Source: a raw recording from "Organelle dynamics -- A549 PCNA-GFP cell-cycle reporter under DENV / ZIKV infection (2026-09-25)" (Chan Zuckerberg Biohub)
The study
Live human lung adenocarcinoma A549 cells, endogenously tagged with PCNA-GFP, were left uninfected (well C2) or infected with dengue (C3) or Zika virus (C4) at MOI 5. 70,000 cells were seeded per well and imaged in 3D on the mantis label-free and light-sheet microscope, 33 fields per condition.

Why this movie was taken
It is one Zika field (MOI 5, well C4) from a systematic collection made to follow a cell-cycle reporter and cell appearance with or without infection; it was not chosen for what it shows. Left: PCNA-GFP in white, a reporter of DNA replication foci in S phase. Right: label-free phase of the same field, one plane. There are 91 frames, 30 min apart, from 3 to 48 h after infection; 0.227 µm per pixel. Virus was added before filming starts. The fluorescence is a projection that may not span the cells' full depth, reduced in size and shown at gamma 0.55 with fixed contrast; bright parts may saturate. Bleaching, drift and focus are uncorrected. No channel reports which cells are infected, and fields of a well may overlap.

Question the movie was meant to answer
How, if at all, do the PCNA signal, cell division, and cell shape and number change over time in a Zika-exposed culture?

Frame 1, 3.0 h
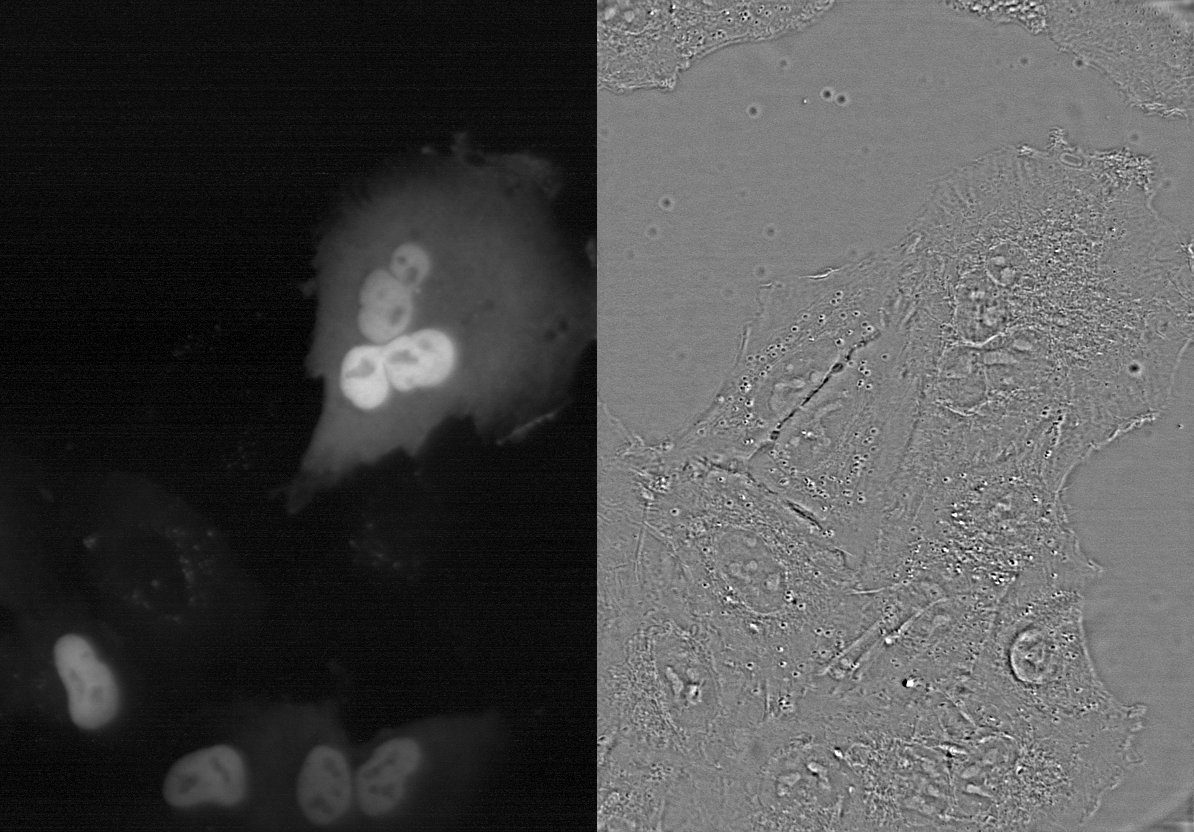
These are A549 lung epithelial cells, spread thin as a loosely joined sheet with free edges facing bare substrate. PCNA is the sliding clamp that holds DNA polymerase on its template. In other work it is diffuse in the nucleus through G1 and G2, gathers into replication foci in S phase, and disperses through the cell when the nuclear envelope breaks down at mitosis. Zika is an RNA virus that replicates on ER membranes in the cytoplasm, so the experiment asks whether infection secondarily disturbs the host's cycle, shape or survival.

At 3 h the virus has probably had time only for entry and early translation, and nothing here marks infected cells. The labelled nuclei hold mostly smooth PCNA that leaves nucleoli dark, with no clear foci, so none is convincingly in mid-S phase, although fine early-S foci could be blurred by projection. No cell is rounded for mitosis. Several cells visible in phase have little nuclear PCNA-GFP, so the reporter follows only part of the population.

The most unusual cell is very large, with several clustered, lobed nuclei apparently sharing one PCNA-containing cytoplasm. It probably arose from failed division before infection, though overlapping cells remain possible; its two brighter nuclear bodies contain more PCNA than the others.

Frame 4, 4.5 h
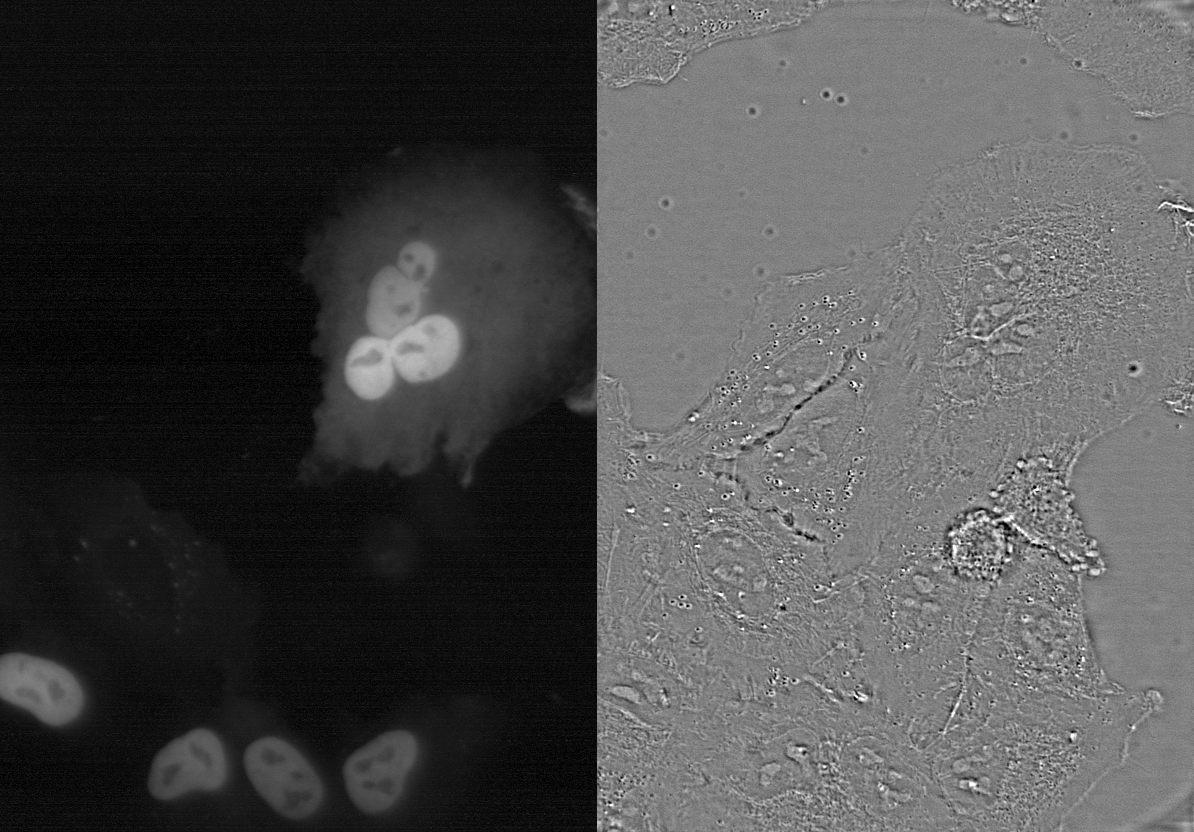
One PCNA-negative or weakly labelled cell at the free edge has most likely gone through mitosis. It pulled in its margins by 3.5 h, was a tight sphere at 4.0 h, and by 4.5 h two granular bodies lie side by side. Actomyosin contraction and loss of adhesion probably drove the rounding. One body is still compact while the other spreads toward bare substrate. Their rough, blebby surfaces suit late cytokinesis, but early apoptotic blebbing is not excluded; respreading with one nucleus each would settle it. A division this early was probably committed before the virus could affect it.

Other nuclei keep smooth PCNA without S-phase foci. Faint puncta around the nucleus of a weakly labelled cell are mostly cytoplasmic, probably autofluorescent lysosomes rather than replication sites.

The multinucleate cell ruffled its outer margin at 3.5 h, then flattened it into a smooth lamella; its cytoplasmic signal dimmed somewhat, perhaps from thinning or bleaching.

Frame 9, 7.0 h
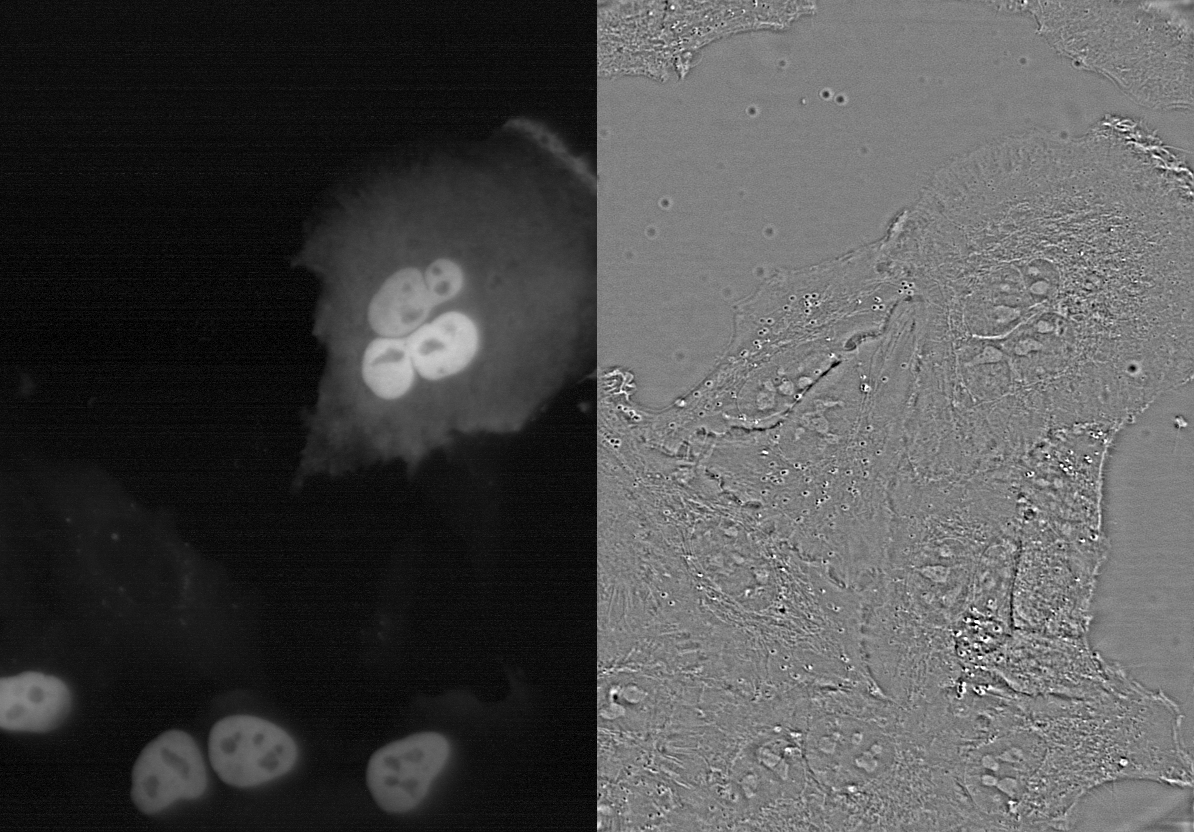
A second cell beside the free edge most likely goes through mitosis. The flat cell adjoining the first pair draws its margins into a taut triangle at 6.5 h, with a granular band across its middle that is probably its chromosome plate. By 7.0 h a straight new border divides its area into two flattening bodies, so it seems to have split and begun respreading within half an hour. It never became a sphere, perhaps because crowded neighbours and the anchored edge kept it stretched. A transient contraction would not explain the new border, but one nucleus in each half is not yet clear.

The first pair is re-adhering, which favours completed mitosis over apoptosis. Its compact body loosened by 5.0 h and both had largely flattened by 6.0 h, presumably as cortical tension fell and adhesions re-formed.

The multinucleate cell formed a vacuole in its outer cytoplasm at 5.0 h. It shrank by 5.5 h and then disappeared. Given this cell's earlier ruffling, it was probably a macropinosome, fluid engulfed by folding membrane and then concentrated. The outer margin is ruffling strongly again at 7.0 h; nothing here ties this to Zika.

Nuclear PCNA stays smooth, without S-phase foci.

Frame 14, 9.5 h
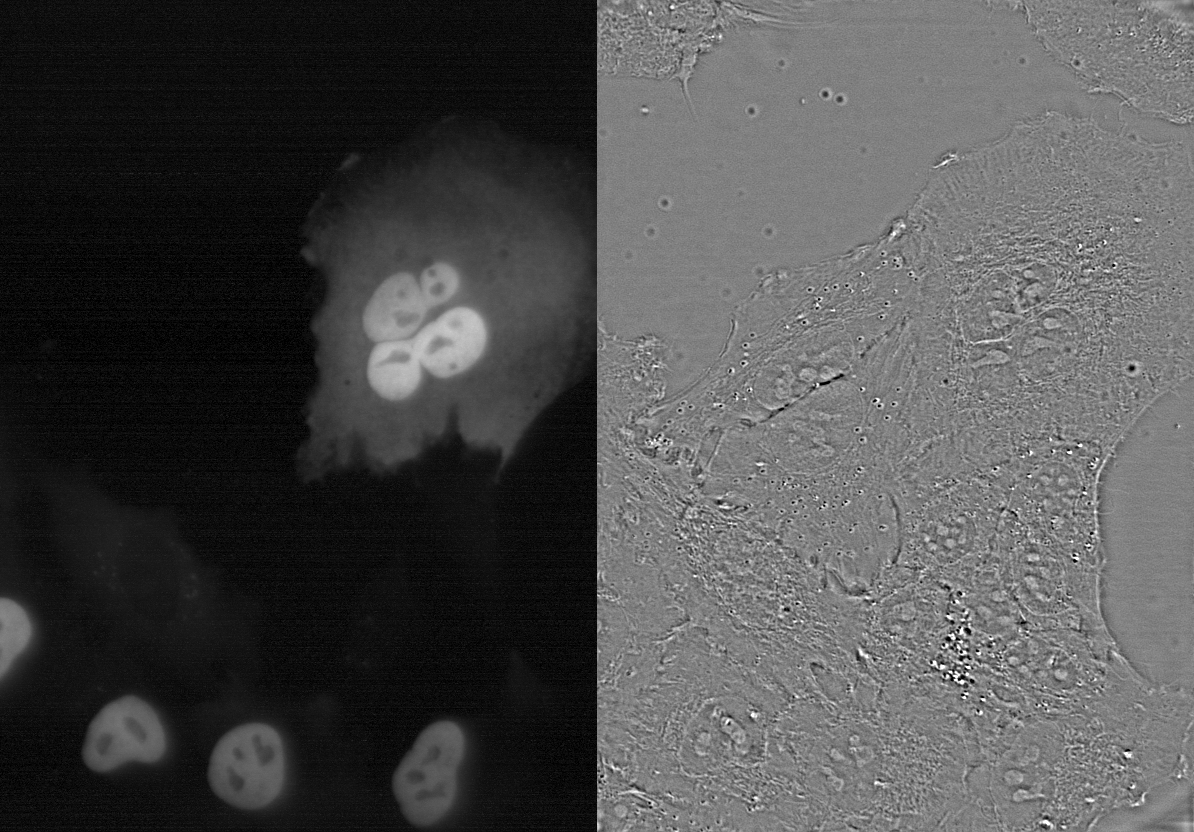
A third cell goes through mitosis, showing that division continues in this Zika-exposed culture. Beneath the multinucleate cell, a flat cell with almost no PCNA-GFP rounds up by 8.0 h, leaving retraction fibres attached to the substrate. Two parallel bars inside it are probably separating chromosomes in anaphase. It has already respread by 8.5 h, much faster than the first pair. At 9.5 h two nuclei with distinct nucleoli lie near its former position and are probably its daughters, so the divisions seen so far are invisible to the reporter.

The cell that contracted to a triangle at 6.5 h has become two flat cells, each with its own striped set of nucleoli by 7.5–8.0 h, which confirms that it divided. The first pair is also flat. Together they line the bare substrate with a smooth concave arc, perhaps under tension from an actin cable.

The multinucleate cell ruffles along its outer edge at 8.5–9.0 h, then flattens again. Labelled lower nuclei shift and reshape as their cells move, but their PCNA stays smooth, without S-phase foci.

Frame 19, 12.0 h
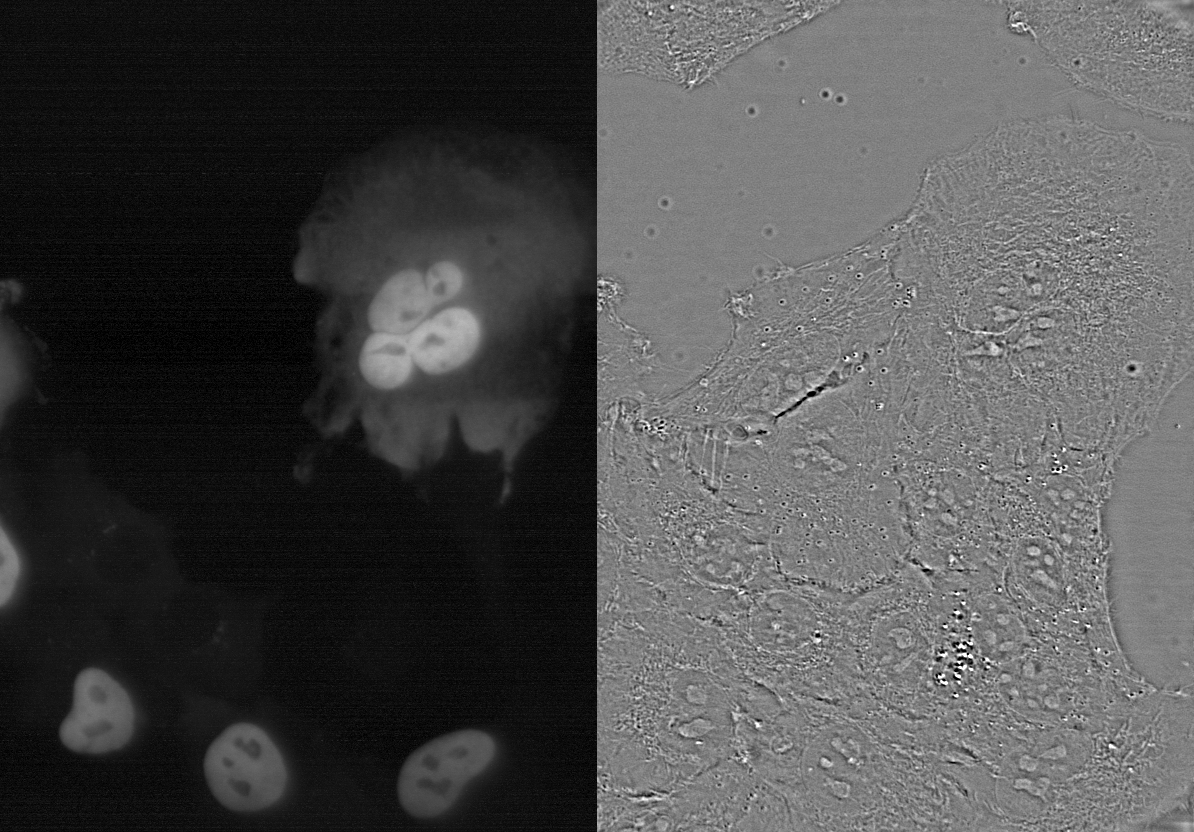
A fourth mitosis runs to completion, again in a cell with very little nuclear PCNA-GFP. The flat, weakly labelled cell below the free-edge pair contracts into a tense spindle by 10.0 h, anchored by retraction fibres and with a structure inside that is probably its condensed chromosomes. By 10.5 h it has become two blebbing bodies, and by 12.0 h two flat neighbours, each apparently with one nucleus. Division thus remains brisk at 12 h, but the cell's infection status is unknown. Its faint perinuclear puncta end up in both daughters, fitting partitioned organelles such as lysosomes. The dim cytoplasmic glow, stronger when the cell was rounded and thick, may be largely autofluorescence.

The multinucleate cell's inner margin, facing its neighbours, retracts into lobes with trailing strands, while its outer lamella ruffles briefly at 11.0 h. The lower labelled nuclei bend and elongate but still form no S-phase foci, so they may be in a long G1 or G2, or arrested; without uninfected cells for comparison, Zika cannot be blamed.

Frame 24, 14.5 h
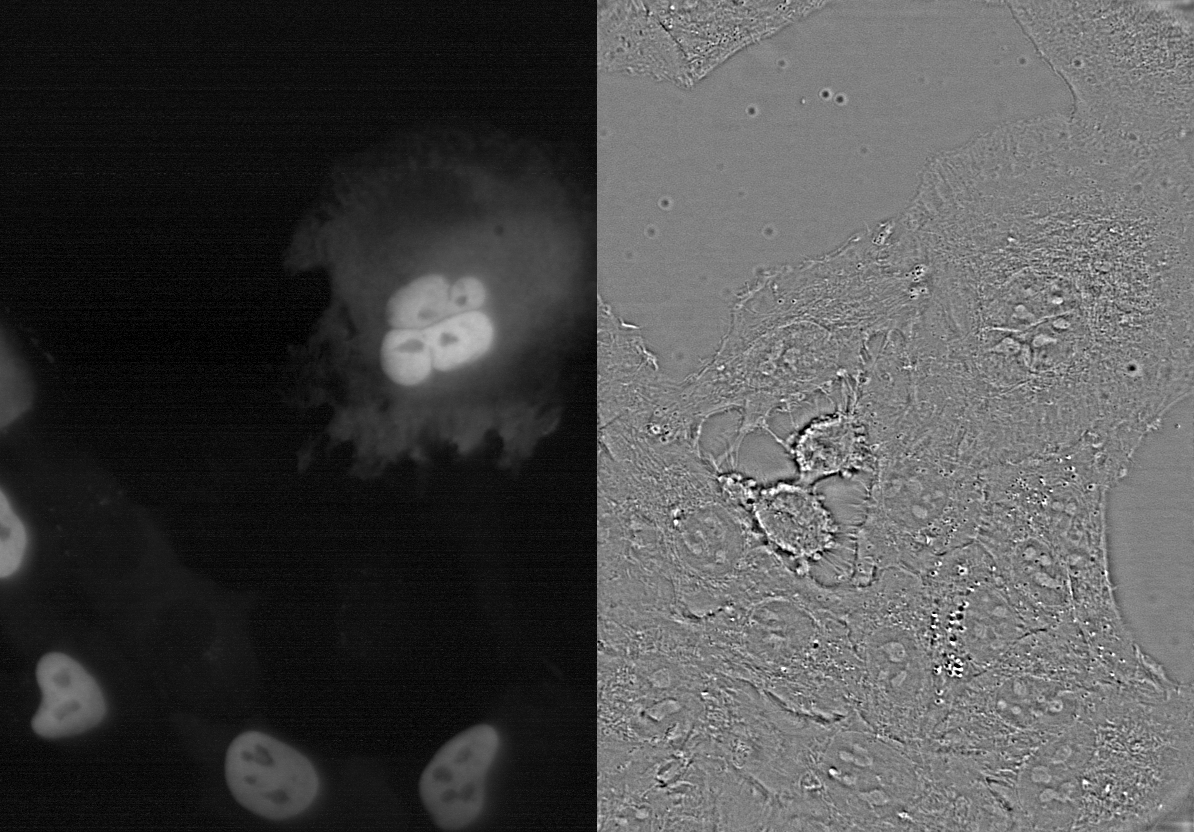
A fifth cell has rounded up and, most likely, divided, so cells are still entering mitosis at 14.5 h after exposure to Zika. The flat cell just inside the free-edge cell has no detectable PCNA-GFP. Its nucleoli become hard to see by 13.5 h, perhaps as they disassemble in prophase. By 14.0 h it is granular and pulling away from a neighbour, and by 14.5 h it is two compact, blebbing bodies joined at a narrow point. Retraction fibres span the bared substrate, keeping adhesion sites that could guide respreading. Late cytokinesis fits the sequence, but apoptotic blebbing is excluded only if both bodies flatten.

The neighbour across the gap advances and meets the multinucleate cell's outer lamella by 14.0–14.5 h, closing the channel between them. The multinucleate cell's nuclei shift together and pack more tightly, while its inner margin frays into finer lobes, probably from continued protrusion and retraction. All labelled nuclei keep smooth PCNA, without clear S-phase foci.

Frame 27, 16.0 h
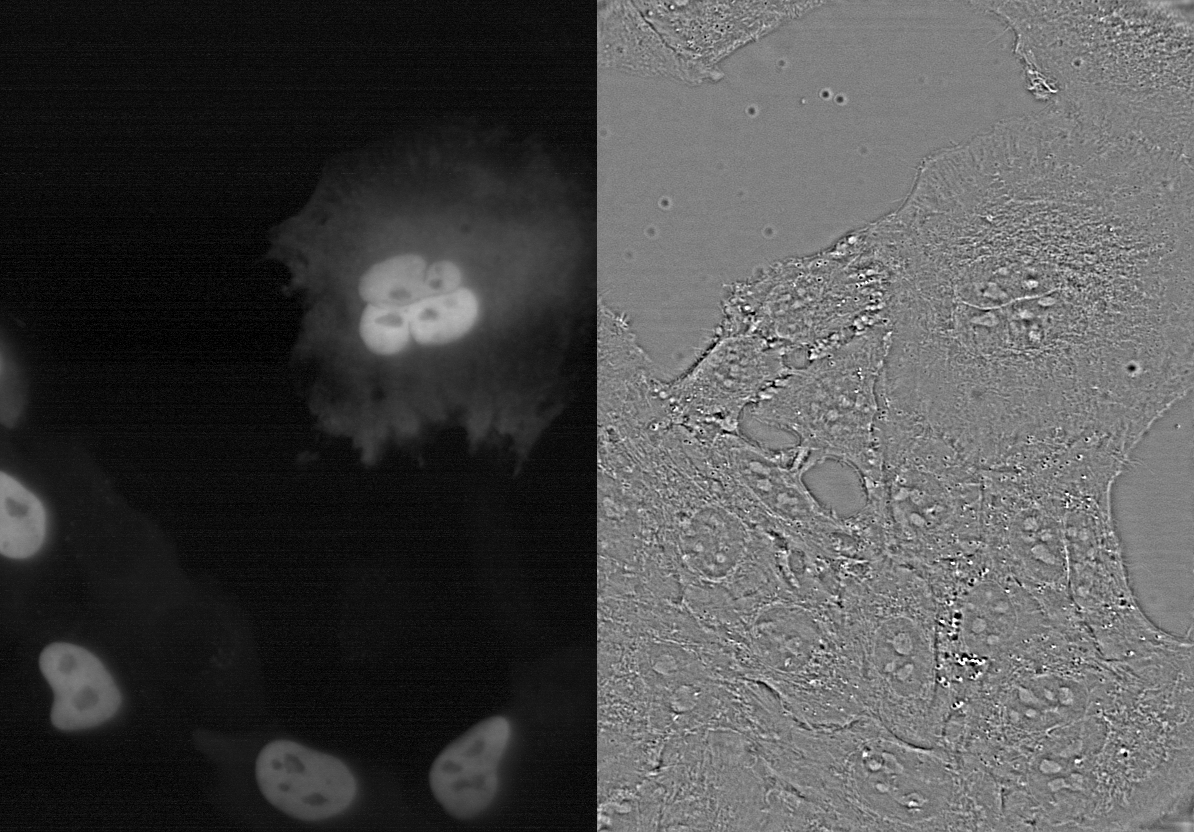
Division is fast here: the fifth pair completes it, and the free-edge cell beside them divides too. Both blebbing bodies from 14.5 h flatten by 15.0 h, and nuclei with nucleoli are visible by 15.5 h, so they are respreading daughters, not apoptotic cells. They have not yet sealed the gaps left by rounding; small islands of bare substrate remain between them.

The free-edge cell is still spread at 15.0 h, though its nucleus is harder to see. At 15.5 h it is two tight spheres held by retraction fibres, and by 16.0 h both have flattened, with rough margins. Late cytokinesis followed by re-adhesion fits best. The daughters show no detectable PCNA-GFP even when rounded and thick. Two neighbours dividing about an hour apart could be sisters, but that is a guess.

The multinucleate cell pushes toward this pair with a pointed protrusion from 15.5 h, and its nuclei shift the same way as one cluster. Labelled nuclei still lack S-phase foci.

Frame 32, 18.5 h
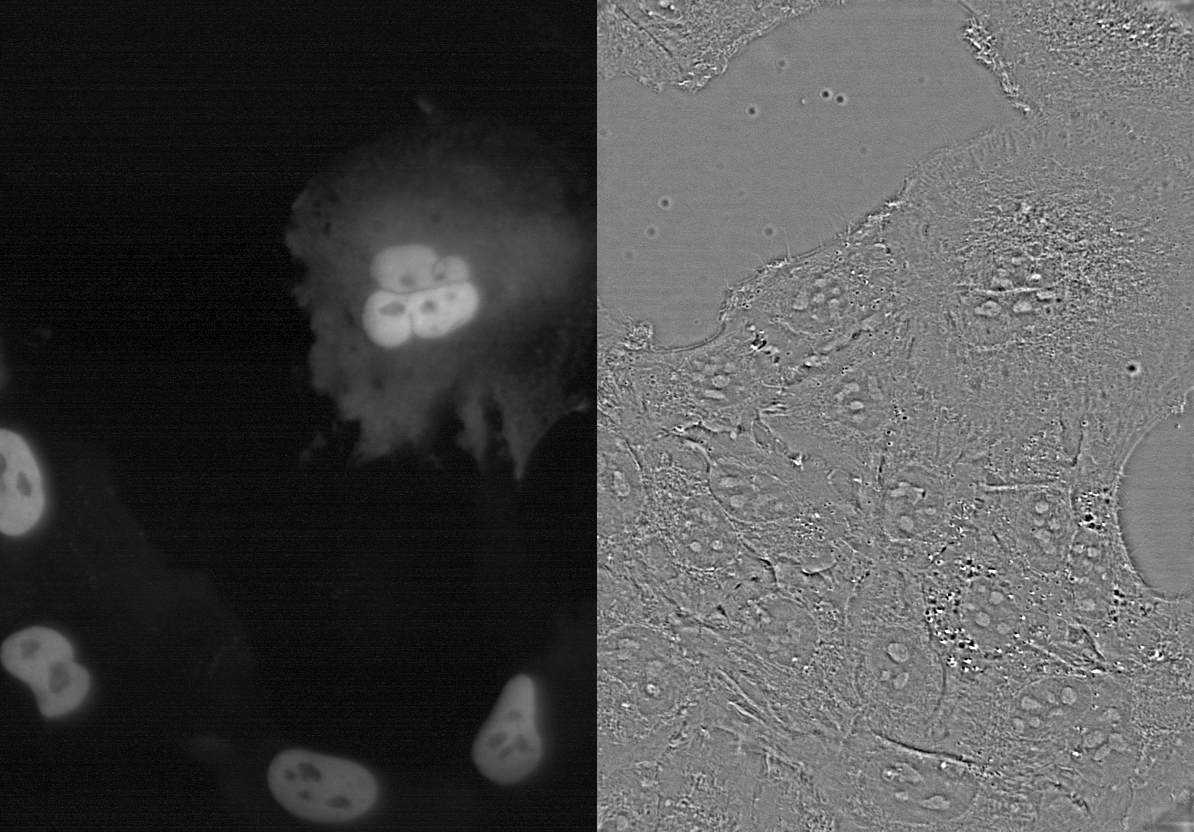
The new daughters finish re-forming the sheet, and no further cell rounds up for mitosis over these 2.5 h. The first gap left by the inner pair's division shrinks to a sliver by 17.0 h, and the second narrows at 17.5–18.0 h and is closed by 18.5 h. Neighbours probably crawled in, perhaps helped by contraction of the gap's rim. The free-edge daughters spread from rough to flat, each with a nucleus and clear nucleoli, confirming that division succeeded.

One lower labelled nucleus deepens its indentation until it looks two-lobed, while another tapers. Their PCNA remains smooth, so this probably reflects mechanical deformation rather than mitosis, and there are still no S-phase foci.

In a cell with little PCNA-GFP, refractile granules spread from one side of the nucleus to surround much of it. They could be lipid droplets or lysosomes; Zika remodels perinuclear membranes in other work, but these granules cannot establish infection.

